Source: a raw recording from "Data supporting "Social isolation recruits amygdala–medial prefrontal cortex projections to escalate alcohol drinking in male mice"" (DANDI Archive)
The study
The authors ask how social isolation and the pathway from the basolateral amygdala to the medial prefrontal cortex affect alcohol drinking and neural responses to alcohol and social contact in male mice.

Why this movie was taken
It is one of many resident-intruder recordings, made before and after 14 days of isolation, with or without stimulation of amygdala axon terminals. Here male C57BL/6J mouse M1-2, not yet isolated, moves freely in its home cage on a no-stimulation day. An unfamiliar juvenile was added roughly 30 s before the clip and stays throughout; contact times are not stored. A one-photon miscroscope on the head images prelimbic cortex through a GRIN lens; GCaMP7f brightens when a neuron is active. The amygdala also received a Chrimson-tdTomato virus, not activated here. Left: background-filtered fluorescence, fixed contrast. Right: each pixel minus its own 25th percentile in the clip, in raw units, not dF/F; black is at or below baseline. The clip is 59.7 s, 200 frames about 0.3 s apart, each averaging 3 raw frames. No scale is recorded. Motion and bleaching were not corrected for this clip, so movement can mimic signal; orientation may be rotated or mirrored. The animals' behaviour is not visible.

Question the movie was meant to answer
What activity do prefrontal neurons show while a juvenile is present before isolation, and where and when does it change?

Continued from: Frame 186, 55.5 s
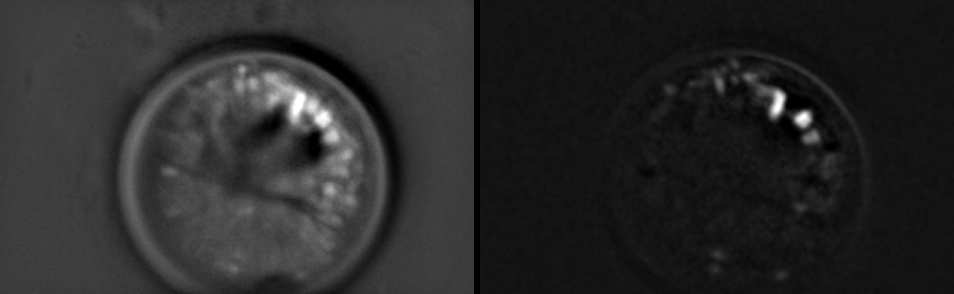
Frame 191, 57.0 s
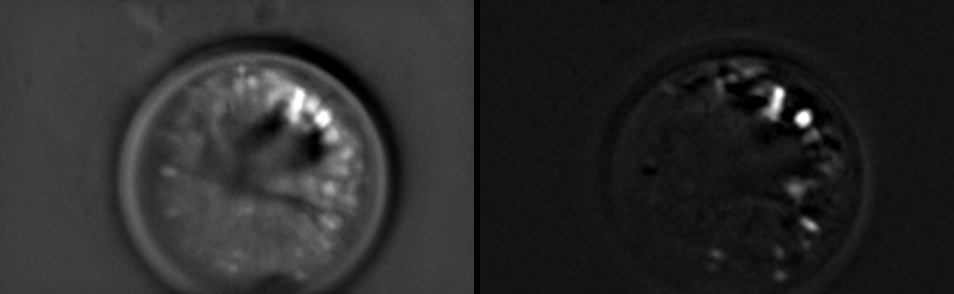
Prelimbic activity extends along the crowded margin to the vessel's end, while the neuron recruited between the elongated signal and the shadow-side cell stays near its maximum. That neuron becomes rounder and its core is at the display limit throughout, so whether it is still gaining calcium cannot be told. The shadow-side cell keeps dimming gradually, so these neighbours diverge further.

Near the vessel's end, two sites turn on almost together: a soft-edged, probably deeper neuron on one side of the vessel and a compact, elongated one on the other. The compact one is faint at 56.1 s; both are clear by 56.4 s and strengthen through 57.0 s. Shared input could drive both, but vessel-like streaks and dark patches grow in step with them, so tissue displacement may contribute and later frames must confirm the rise.

The elongated signal stays strong, with its outer end now brighter than its inward end; broadening of the inward end and darkening beside the curved band may be movement. The weak opposite-edge cell persists, and the far-side cell remains at its resting level below baseline.

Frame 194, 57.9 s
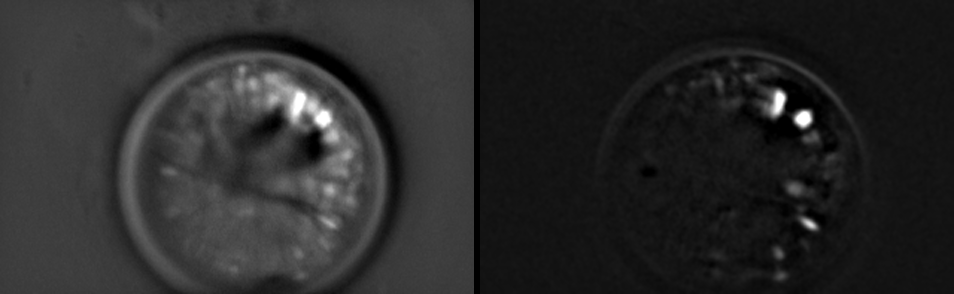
A prelimbic neuron toward the opposite edge switches on as the paired recruitment at the vessel's end becomes better supported. The opposite-edge cell, at the site active early in the clip, is near baseline at 56.4 s and clear by 57.3 s, probably a fresh burst of spiking; another cell beside it stays modestly active and a third nearby fades by 57.6 s. Both vessel-end neurons stay lit at 57.3–57.6 s while the vessel-like streaks and dark patches fade, so displacement alone does not explain their rise. The soft-edged neuron peaks at about 57.3 s and dims slightly by 57.9 s, whereas the compact one climbs until 57.6 s, so any shared drive may have ended at slightly different times.

The recently recruited margin neuron remains at the display limit, which hides its course, while the shadow-side cell beside it remains weak. The elongated signal stays strong, but the streaks on its inner flank at 57.9 s arrive with a growing rim arc and are probably movement. The curved band fades and breaks up, partly for the same reason.

The far-side spot stays at its resting level below baseline.

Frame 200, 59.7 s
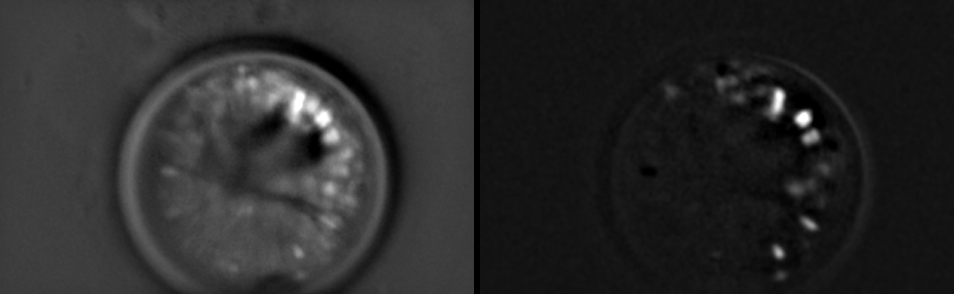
Prelimbic activity re-engages neurons that had been weak, so the clip ends with the active set still changing rather than settled. The shadow-side cell beside the margin neuron at the display limit reverses its decline: it begins to brighten by 58.5 s, is clear by 58.8 s and keeps climbing in place to 59.7 s while the rim arc weakens, returns and weakens again, which favours calcium from renewed spiking. The neuron toward the opposite edge that has just switched on doubles in brightness by 58.8 s, then holds and also stands out in the fluorescence view.

The compact vessel-end neuron and, more slightly, its soft-edged partner dim as a diffuse neighbour grows, as expected while calcium from their bursts is cleared. The elongated signal loses its inner-flank streaks, supporting movement there, and its core narrows slightly.

Across the minute, sparse neurons were recruited in discrete bursts, some cells more than once and mostly along the margin. Their onsets grouped most clearly at 41–45 s, when about a dozen sites joined, but the network never fired as a whole; without contact times, none of this can be tied to the juvenile.

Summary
Prelimbic neurons integrate amygdala, thalamic and hippocampal input under local inhibition. Spiking admits calcium, and GCaMP7f reports it as smoothed brightening. Here a sparse, changing set of neurons was active, mostly along one crowded lens margin. Each event typically rose over about 1–3 s, then fell smoothly, taking a median of 4.7 s to lose half its rise. Onsets therefore mark recruitment well, but long glows and slow fades say little about continued firing.

Separate cells switched on between 1.2 and 6.0 s, then a blurred, probably deeper neuron climbed from 9.6 to 12.6 s. Three neighbouring margin signals followed at 13.2–16.5 s, one of them a neuron already lit at the start. The opposite-edge cell joined at 21.3 s, two far-side cells at 23.1 s, other margin cells at 30.9–34.8 s and lens-edge cells at 33–36.6 s.

An elongated margin signal, probably two adjoining neurons, rose from about 34 s at its outer end and from 42.0 s at its inward end, which reached the display limit at 44.7–49.2 s. About a dozen sites across the field joined at 41–45 s. The neuron between the elongated signal and the shadow-side cell climbed from 53.4 s, vessel-end cells joined at 56.4 s, an opposite-edge cell from 57 s, and the shadow-side cell rebounded from 58.5 s. Tissue displacement stayed small beside a cell's width but made some small changes unreliable.

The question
The movie answers partly. It shows where and when activity changed with a juvenile in the cage: individual neurons were recruited in discrete bursts, several of them repeatedly, without a burst of the whole network. The crowded margin contributed most, as at 13.2–16.5, 31–36.6, 39.0–48.6 and 53.4–59.7 s. Cells elsewhere joined at 21.3–24.0, 43.8–46 and 57–58.8 s. The clearest grouping, at 41–45 s, included both.

It cannot show that the juvenile caused any of this, because contact times, behaviour and a period before the juvenile's arrival are missing. Nor can one clip show an effect of isolation. Changes overlapping rim arcs or vessel-like streaks, notably at 22.5, 36.6 and 39.3 s, are the least certain.

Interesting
1. About 12 of some 40 sites switched on within 3 s around 41–45 s, somewhat more than when each cell's onsets were shuffled in time (about 3% of shuffles), though not at a 1.5 s scale. It could be a social contact, a change of arousal or movement, or chance. Confidence is low to moderate. Aligning motion-corrected traces from the whole session to scored contact and head movement would test this.

2. Decay is slow in nearly all cells, and also in a later recording from this mouse and one from another mouse (medians 3.6 and 5.1 s). In fly visual neurons GCaMP7f fell by half in about 0.3 s after a stimulus (PMC10060165). Slow calcium clearance with strong indicator expression is one explanation, prolonged firing or processing of the recording another. Neighbours that light together and then part, as at 13.2–18.6 s, may therefore differ only in decay; a renewed rise in one, as on the far side at 26.4 s, is better evidence of separate drive. I am confident of the decay but not its cause. Simultaneous electrophysiology would settle it.

3. The far-side cell is below its own baseline at 0, about 38–43 and 55–59.7 s. It decays smoothly to this level after each of its bursts (about 1, 8, 23, 26 and 44 s), so the dark spot is probably its resting state beneath a 25th-percentile baseline raised by slow decay, not inhibition. Confidence is moderate to high; a baseline taken from the whole session would test it.

